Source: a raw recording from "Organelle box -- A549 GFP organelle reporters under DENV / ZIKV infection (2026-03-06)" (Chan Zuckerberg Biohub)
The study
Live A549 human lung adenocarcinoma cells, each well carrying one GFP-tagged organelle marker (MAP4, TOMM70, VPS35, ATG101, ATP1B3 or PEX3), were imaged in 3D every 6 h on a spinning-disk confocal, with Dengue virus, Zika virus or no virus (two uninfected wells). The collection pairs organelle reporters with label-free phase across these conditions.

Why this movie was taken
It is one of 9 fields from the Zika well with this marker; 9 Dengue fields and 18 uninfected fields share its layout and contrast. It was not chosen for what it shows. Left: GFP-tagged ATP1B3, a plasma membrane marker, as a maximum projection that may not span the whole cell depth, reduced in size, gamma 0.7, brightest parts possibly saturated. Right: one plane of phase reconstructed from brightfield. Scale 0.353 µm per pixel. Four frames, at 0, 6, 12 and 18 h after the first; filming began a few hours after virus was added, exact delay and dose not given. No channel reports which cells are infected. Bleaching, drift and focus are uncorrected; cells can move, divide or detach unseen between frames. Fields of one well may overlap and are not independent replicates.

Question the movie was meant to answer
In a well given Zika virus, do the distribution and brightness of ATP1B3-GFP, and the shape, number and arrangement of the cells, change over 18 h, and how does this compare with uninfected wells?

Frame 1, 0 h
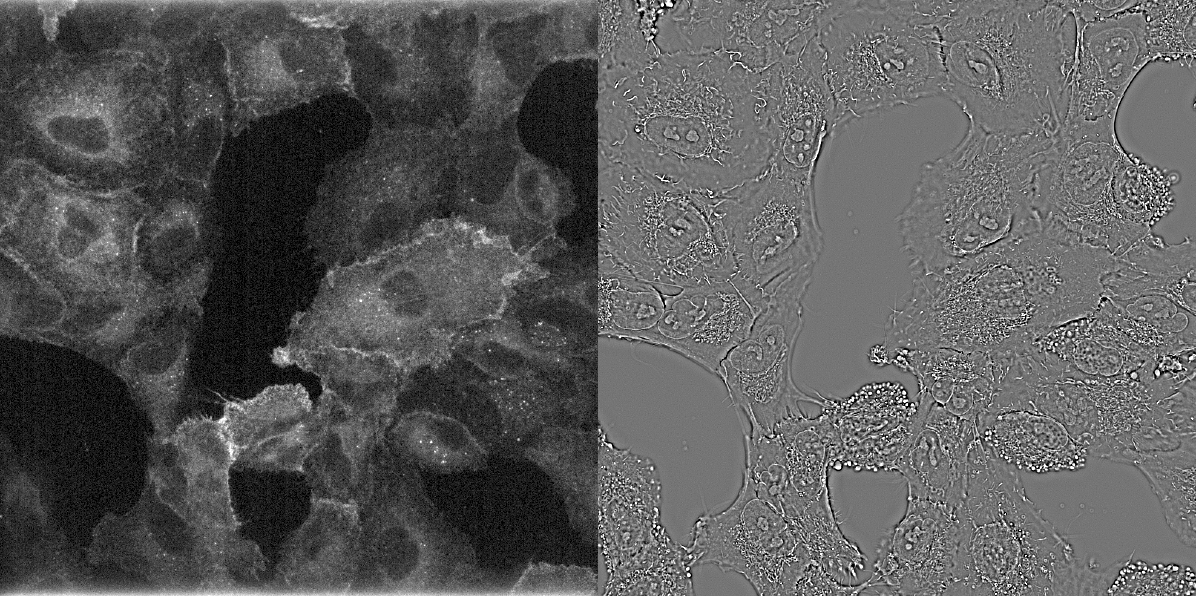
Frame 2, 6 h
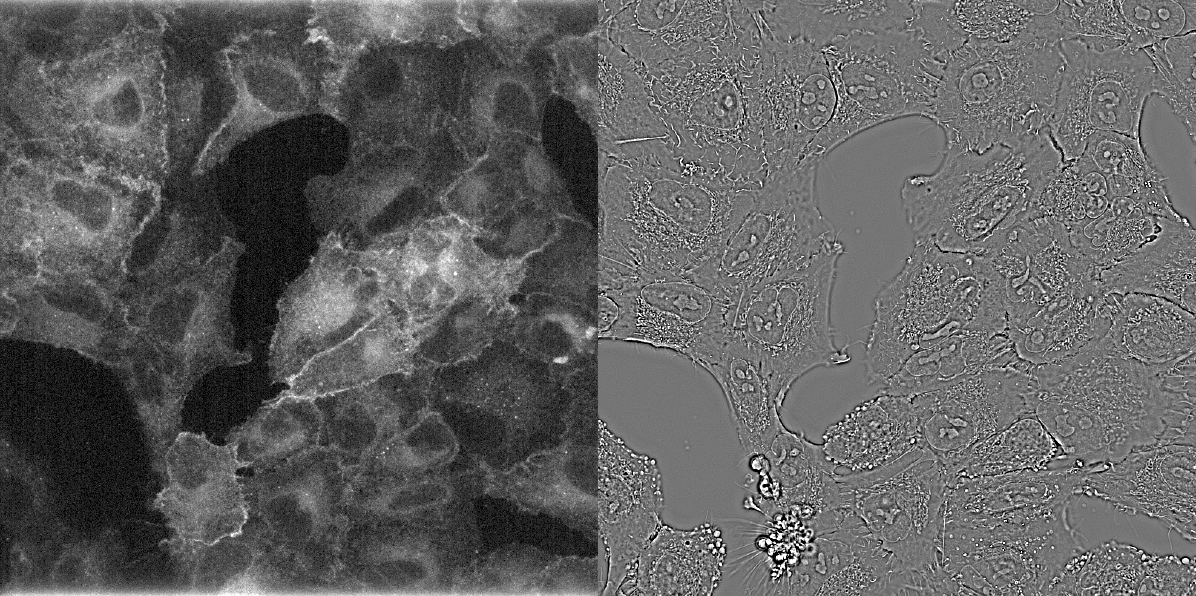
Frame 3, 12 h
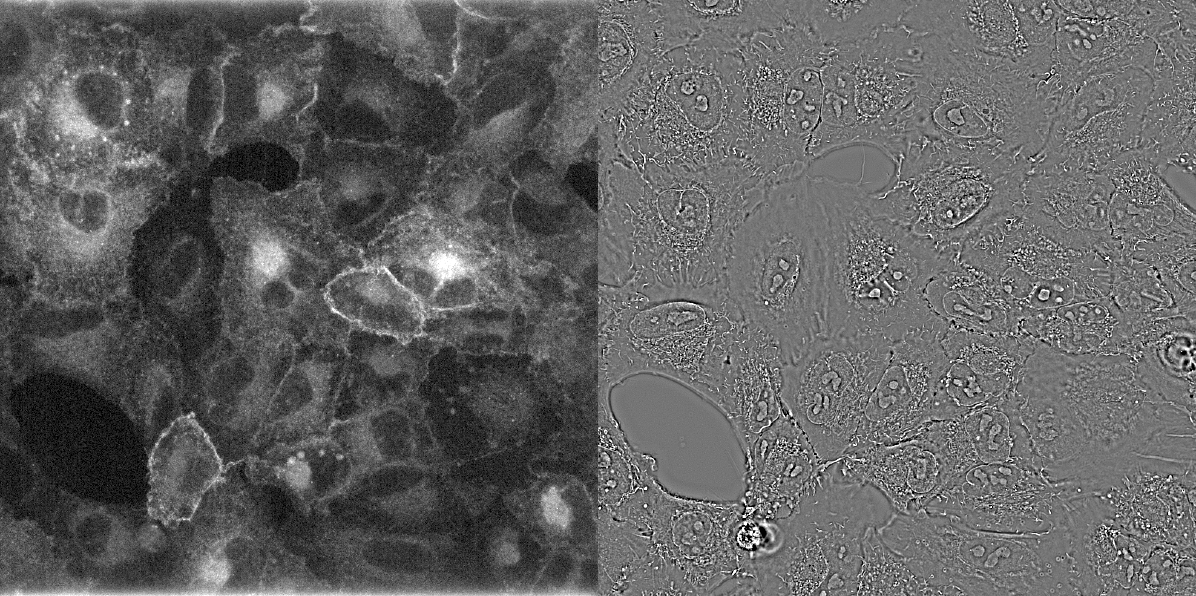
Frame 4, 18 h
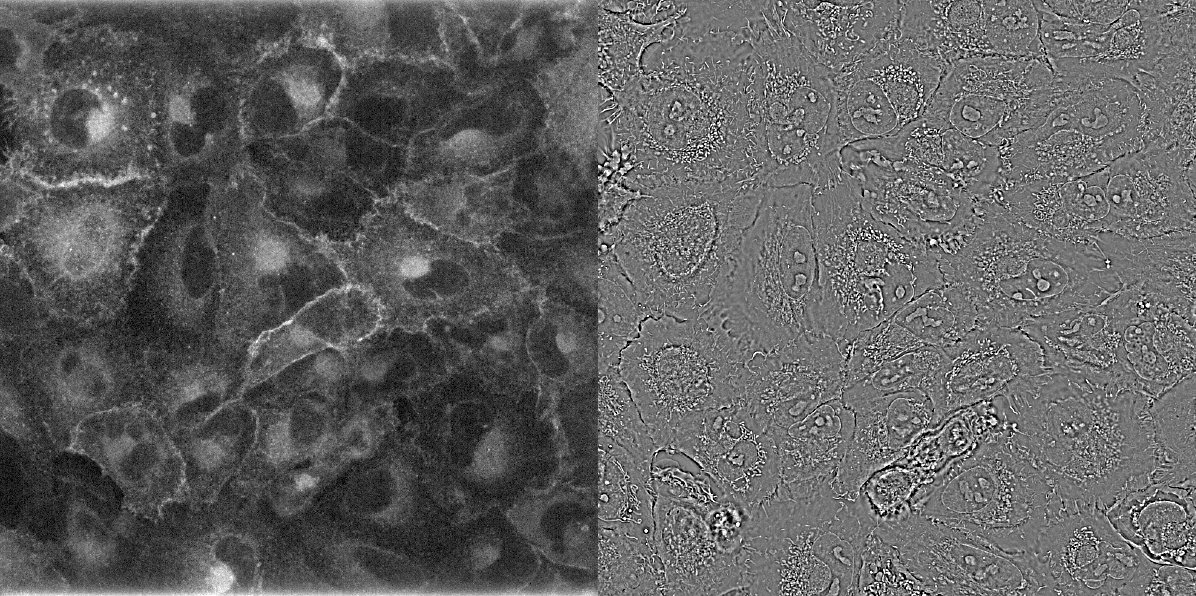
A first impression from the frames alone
ATP1B3 collects into one compact juxtanuclear mass per cell, between 6 and 12 h. The pump subunit goes from diffuse perinuclear haze to a dense pool, usually single, beside the nucleus. Isolated patches by the notes' fixed criterion number 3, 4, 12 and 20 here, against 3 to 6 at 18 h in four uninfected fields. A plasma-membrane protein held in one inner compartment fits ER remodelled by Zika. A compacted Golgi, a recycling-endosome cluster or an aggresome-like deposit would look the same. The compartment's identity is open, and the evidence comes from one well.

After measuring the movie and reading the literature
Pump protein pools beside nuclei in Zika well
In one well of lung cells given Zika virus, a tagged sodium-pump subunit normally used to mark the cell surface gathers, mostly from 12 hours of filming on, into dense lumps beside the nucleus that resemble the known membrane factory the virus builds, although no marker was available to prove what the lumps are.

What this cannot show comes first. No channel marks infected cells, ER, Golgi or virus, and there is one Zika well, so what the masses are, and whether virus caused them, is inferred.

ATP1B3, a sodium-pump subunit, was used to mark the cell surface. At first the tagged protein outlines cells and forms a faint perinuclear haze. By 12 h, and more by 18 h, many cells carry a dense mass beside the nucleus. A separate detector found 2, 1, 8 and 15 high-contrast patches over the four frames, so the reported timing holds.

The rise repeats in both other Zika movies opened (13 and 10 patches at 18 h), against 2 and 2 in two uninfected wells. It is not exclusive: one Dengue field had 12, and two folders assumed to be uninfected had 9 and 4. Uninfected pools are broader, median 113 against 71 um2. In a partly blind score, sharp masses with a granule-poor core made up 9 of 20 Zika patches, 1 of 10 Dengue and 0 of 18 uninfected. Measured edge sharpness and contrast did not differ, and a simple blob measure was already higher in Zika fields at 0 h.

The label-free plane gives the most useful clue. Under many Zika masses lies a smooth disc with granular organelles pushed into a ring; in uninfected cells haze and granules coincide. The granularity ratio at 18 h is about 1.0 in Zika and Dengue and 1.3 in uninfected fields, though one Zika field overlaps the controls. This independent plane also argues against a projection artefact, although image reduction could blur fine puncta into an even mass.

The likeliest explanation (about 65%) is the known flavivirus main replication compartment, ER drawn into a perinuclear body of 50-300 um2 from about 16 h after infection (related work). Pump beta subunits can be retained in the ER of alveolar cells, so the reporter may light the compartment because some of it is already there. Field GFP rose no more than in controls. A compacted Golgi or recycling endosome remains the main rival (about 18%).

No paper comes with the record, and searches found none placing ATP1B3 in this compartment. The nearest opened paper, PMC10754076, already shows the structure with an ER marker in HeLa. What is left is modest: a surface-pump reporter and label-free phase showing a similar body in A549 cells. Loss of pump from the surface was not measured.

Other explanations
1) Compacted Golgi or recycling-endosome cluster at the centrosome, about 18%. For: juxtanuclear, and softer pools at the same site in uninfected cells. Against: many are large even plateaus; Zika is reported to spread Golgi over the compartment's surface or core. Not excluded without markers.
2) Crowding, cell thickening or time in culture, about 6% as the whole cause. For: uninfected counts rise, to 9 strict patches in one field; phase contrast rises at 18 h in all fields. Against: per-area counts, smaller patches and the 9/20 vs 0/18 score.
3) Aggresome or lysosomal deposit, about 5%. For: round, dense, puncta in some cells. Against: sharp form 0 of 18 in uninfected patches with the same tag; interiors look even, at this resolution.
4) Well, clone or position effect unrelated to virus, about 5%. For: one Zika well, slightly higher blob baseline at 0 h. Against: strict counts similar at 0 h (2, 1, 3 vs 1, 0); Dengue shifts the same way in phase.
5) Projection or display artefact, about 1%. A maximum projection brightens where cells are thick and image reduction can blur many puncta into a plateau. Against: gamma was inverted before measuring, neighbours in the same frame lack masses, and the separate single-plane phase shows a matching disc.

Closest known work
PMC10754076 (opened, part read): nearest. Live imaging of a synthetic ER marker in HeLa; Zika concentrates ER into perinuclear main replication compartments, 50-300 um2, rising from 16 h; Dengue too. Same: place, size, rough timing. Different: ER marker, HeLa, viral markers included; no surface pump or label-free exclusion in the passages read.
PMC7708840 (opened, passages): dense perinuclear ER crescents with dsRNA, NS2B, NS4B in U87.
PMC13517270 (opened, passages): toroidal or spherical Zika compartment beside the nucleus, recruiting ER, Golgi at surface or core.
PMC7073107 (opened, passages): ER retention of pump beta subunit in alveolar cells including A549 under high CO2; no virus.
PMC7363852 (opened, passages): pump inhibitors block Zika RNA synthesis; no pump localisation in those passages.
PMC8435300 (abstract only): tomography of Zika factories, Golgi barely visible.
Left as new: this structure seen, if the identification holds, through a sodium-pump reporter and label-free phase in A549. I found no paper showing ATP1B3 there; the search covers titles and abstracts only.

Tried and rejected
Difference-of-Gaussians counts respond to membrane edges and puncta and differed at baseline; replaced by half-maximum region shape. Edge sharpness and patch contrast did not separate conditions. With no shape or size filter beyond 400 um2 (contrast >1.75), separation at 18 h is weaker: Zika 42, 29, 39, 44; Dengue 43; uninfected 25, 29, 23, 26. Field-overlap correlation found none (best 0.055) but was not run on a known overlap, so it does not prove independence. Cells were not tracked across 6 h gaps; masses per cell, nuclear indentation and surface GFP were not counted. View requests for three unopened folders failed; they were read from disk and are flagged.

